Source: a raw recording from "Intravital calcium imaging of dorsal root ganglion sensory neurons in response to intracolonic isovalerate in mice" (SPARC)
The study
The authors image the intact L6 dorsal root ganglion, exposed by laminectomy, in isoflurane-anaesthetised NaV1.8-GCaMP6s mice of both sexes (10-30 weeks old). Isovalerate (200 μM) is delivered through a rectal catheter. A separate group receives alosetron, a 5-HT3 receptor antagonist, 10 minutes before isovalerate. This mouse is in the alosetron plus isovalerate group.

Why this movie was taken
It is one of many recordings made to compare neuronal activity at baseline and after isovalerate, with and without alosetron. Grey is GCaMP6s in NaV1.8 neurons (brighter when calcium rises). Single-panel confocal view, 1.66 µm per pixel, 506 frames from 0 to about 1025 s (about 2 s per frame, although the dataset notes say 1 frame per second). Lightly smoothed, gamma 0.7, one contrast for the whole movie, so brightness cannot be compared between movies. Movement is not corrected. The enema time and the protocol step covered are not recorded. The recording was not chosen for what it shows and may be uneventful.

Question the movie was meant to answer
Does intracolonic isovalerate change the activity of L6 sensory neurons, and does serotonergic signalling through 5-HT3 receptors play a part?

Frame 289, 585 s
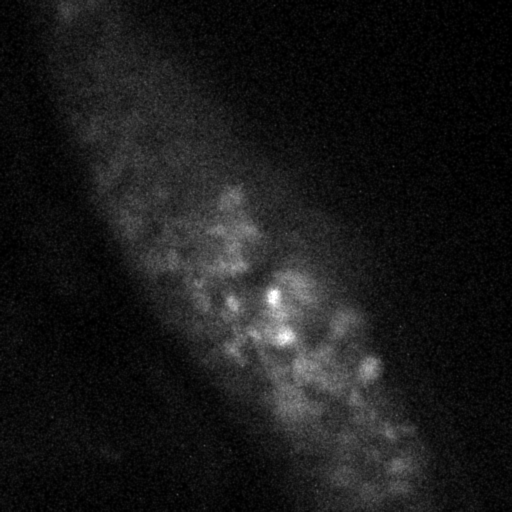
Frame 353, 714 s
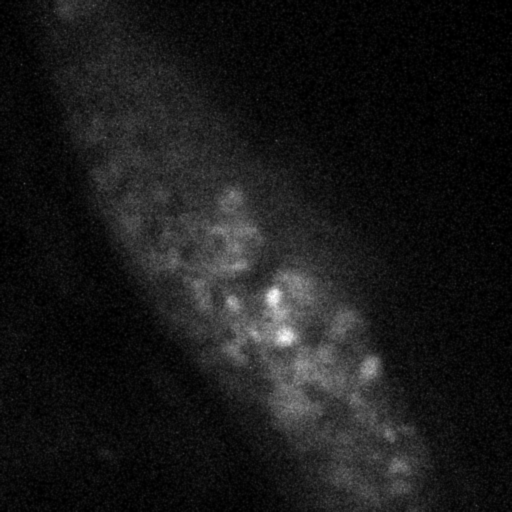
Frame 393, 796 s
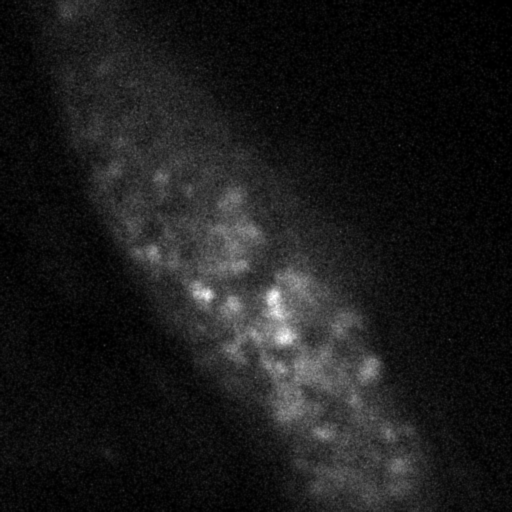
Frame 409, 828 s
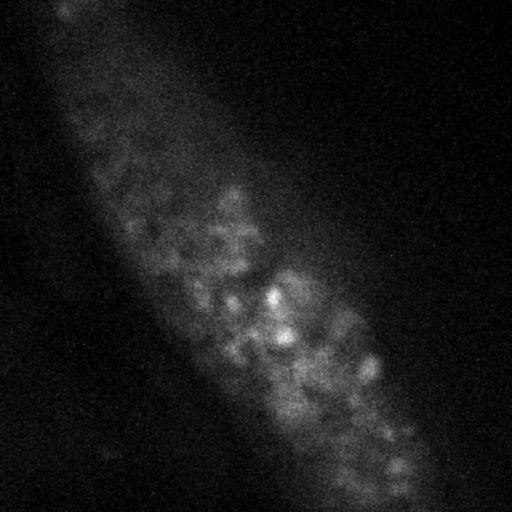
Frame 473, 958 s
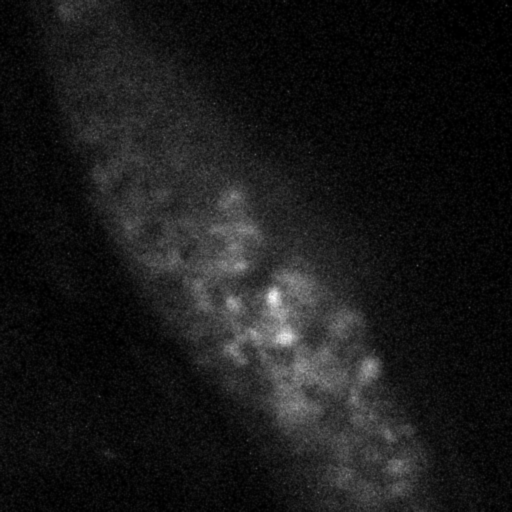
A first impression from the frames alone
One near-synchronous calcium rise in at least eleven scattered neurons, once in 17 minutes. Frames: at 796 s many separate somata stand out that are at rest at 788 s and again at or near rest by 818 s. The notes measured under about 0.5 µm of shift, a steady edge cell and unequal decays. Established: sensory somata lack chemical synapses onto one another, and clustered firing of adjacent cells was reported after nerve injury but not after sham surgery (PMC12140901). Inference: a single brief input reaching many receptive fields (colonic or pelvic floor contraction, movement, enema or catheter handling, touch or a gasp) drove a distributed set. Coupling through satellite glia is less natural because silent cells lie between responders. The background predicts a chemical response, not a single synchronous pulse.

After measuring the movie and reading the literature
Scattered sensory neurons light up together once
In one anaesthetised mouse, about 17 separate nerve-cell spots scattered across a sensory ganglion lit up within about two frames of each other and faded over several frames; the cause was not recorded, though one brief stimulus shared by many nerve endings is the simplest guess.

What cannot be tested comes first. The cause of this event needs a stimulus log, breathing or colonic pressure trace, a nerve block or labelled colon neurons. The record has none, so the interpretation stays open.

The observation holds. A primary sensory neuron reports its own patch of tissue, so many rising together is notable. At frame 393, 19 soma-sized loci brighten across the ganglion. Merging neighbours closer than 25 µm leaves 17, or 18 across three frames, out of 51 loci ever active in the movie. Shuffled onsets of all 51 gave a 99th percentile of 6 in three frames against 17. The rises are 39 to 241%, and 18 of 19 are still raised in the next frame.

It is unlikely to be optical. An empty corner, tissue sharpness and two bright cells are steady. Measurements that cut the other way are small: non-responding tissue brightens by about 4%, the field shifts about 0.3 µm, some row bands deviate by 2-4 SD in frames 393-394, and negative loci peak at six. The processing, gamma and fixed contrast could not light selected cells for several frames, although clipping makes sizes approximate.

Two corrections to the first account. Starts are staggered by about a frame. And three of the 19 cells co-rose in two earlier episodes, beyond chance for these cells. But 13 of 19 never fired again, and over all loci the rest of the movie is not above chance (p=0.10), so no wider series is shown.

Co-onsets above chance appear in 3 of 5 other movies even after motion-like loci are removed, one without alosetron. Two show none. The repeats are slower and more staggered, so they show joint recruitment and not the same event.

A brief shared peripheral input is the simplest guess, about 60%. Responders are not significantly clustered and most close neighbours are silent, which disfavours glial coupling and the clustered firing described after nerve injury, though 19 loci cannot exclude loose clustering. Colorectal afferents are scattered in L6. Against it, there is no tissue jolt, while imposed distension moved ganglia more than 30 µm ex vivo, and nothing links these cells to the colon. A pull on the nerve, catheter handling or touch would look the same.

The nearest paper opened is PMC12140901; what is left as new is a scattered, uncommanded co-activation without stated nerve injury, cause unknown. The readable record does not mention it, and the source paper was not read. The practical value is a caution: one unlogged event supplied the only large activity of 13 of 19 cells and could inflate counts of active neurons.

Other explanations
1. Clustered firing within the ganglion from vessel motion, sympathetic activity or surgical injury: about 15%. For: sporadic multi-cell event in an exposed ganglion; NaV1.8 neurons can co-express Piezo2. Against: no significant clustering; never seen in sham or normal mice there. Vessels cannot be seen here. 2. Mechanical disturbance of ganglion or nerve by the preparation: about 15%. For: scattered axons could be excited together, small shifts at 393-394. Against: displacement small; a pull outside the field is invisible. 3. Satellite-glial or gap-junction coupling: about 3%. Against: silent cells between responders, 0.78 mm extent; no blocker tested. 4. Focus, brightness, movement or chance: about 3%. For: diffuse 4% rise, slight shift. Against: steady corner, cells and sharpness, several-frame unequal decay, shuffles. 5. Isovalerate/serotonin chemical response: about 4%. Against: single short rise; enema time unknown.

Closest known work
Nearest: PMC12140901 (opened, passages): clustered simultaneous firing of adjacent DRG neurons in vivo after nerve injury, none in sham or normal mice. Same: sporadic joint calcium rises. Differs: nerve-injured ganglia, clusters near vessels; here scattered loci and no stated nerve injury. Its parent study PMC8776619 could not be opened. PMC6513768 (opened, passages): 90.8% of recorded colorectal afferents in L6, most classes widespread, high-threshold muscular ones caudal; imposed stimuli, ex vivo. PMC7991386 (opened, passages): optical recording of DRG responses to distension, ex vivo, with over 30 µm movement. PMC11017743 (opened, passages): in vivo spontaneous transients mostly silenced by lidocaine on the nerve, in inflamed mice; no synchrony analysis in what I read. PMC6625980 (opened, passages): 4.3% of DRG neurons spontaneously active under anaesthesia; no co-activation analysis in what I read. Left as new: only an uncommanded, scattered co-activation in an L6 ganglion without stated nerve injury, cause unknown.

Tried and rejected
Rejected as full explanations: brightness step, focus change, bulk movement, repeated frames, chance overlap, double counting of somata, a single scan-line onset boundary. Display processing: smoothing, gamma and one fixed contrast cannot make a multi-frame rise in some loci and not others; gamma was undone, but the brightest pixels are clipped (up to 201 per frame) and 8-bit scaling makes dF/F approximate. These are single confocal panels, no projection is stated; a projection or frame averaging could merge depths or blur timing but not create the event. Excerpting: the whole 506-frame file was analysed. My earlier wording, that the main event is the extreme of a small series, is withdrawn: across all loci the rest of the movie is not above chance. First batch on other movies died without output and was rerun. Some peaks elsewhere, e.g. 11_3c frame 342, are motion edges.

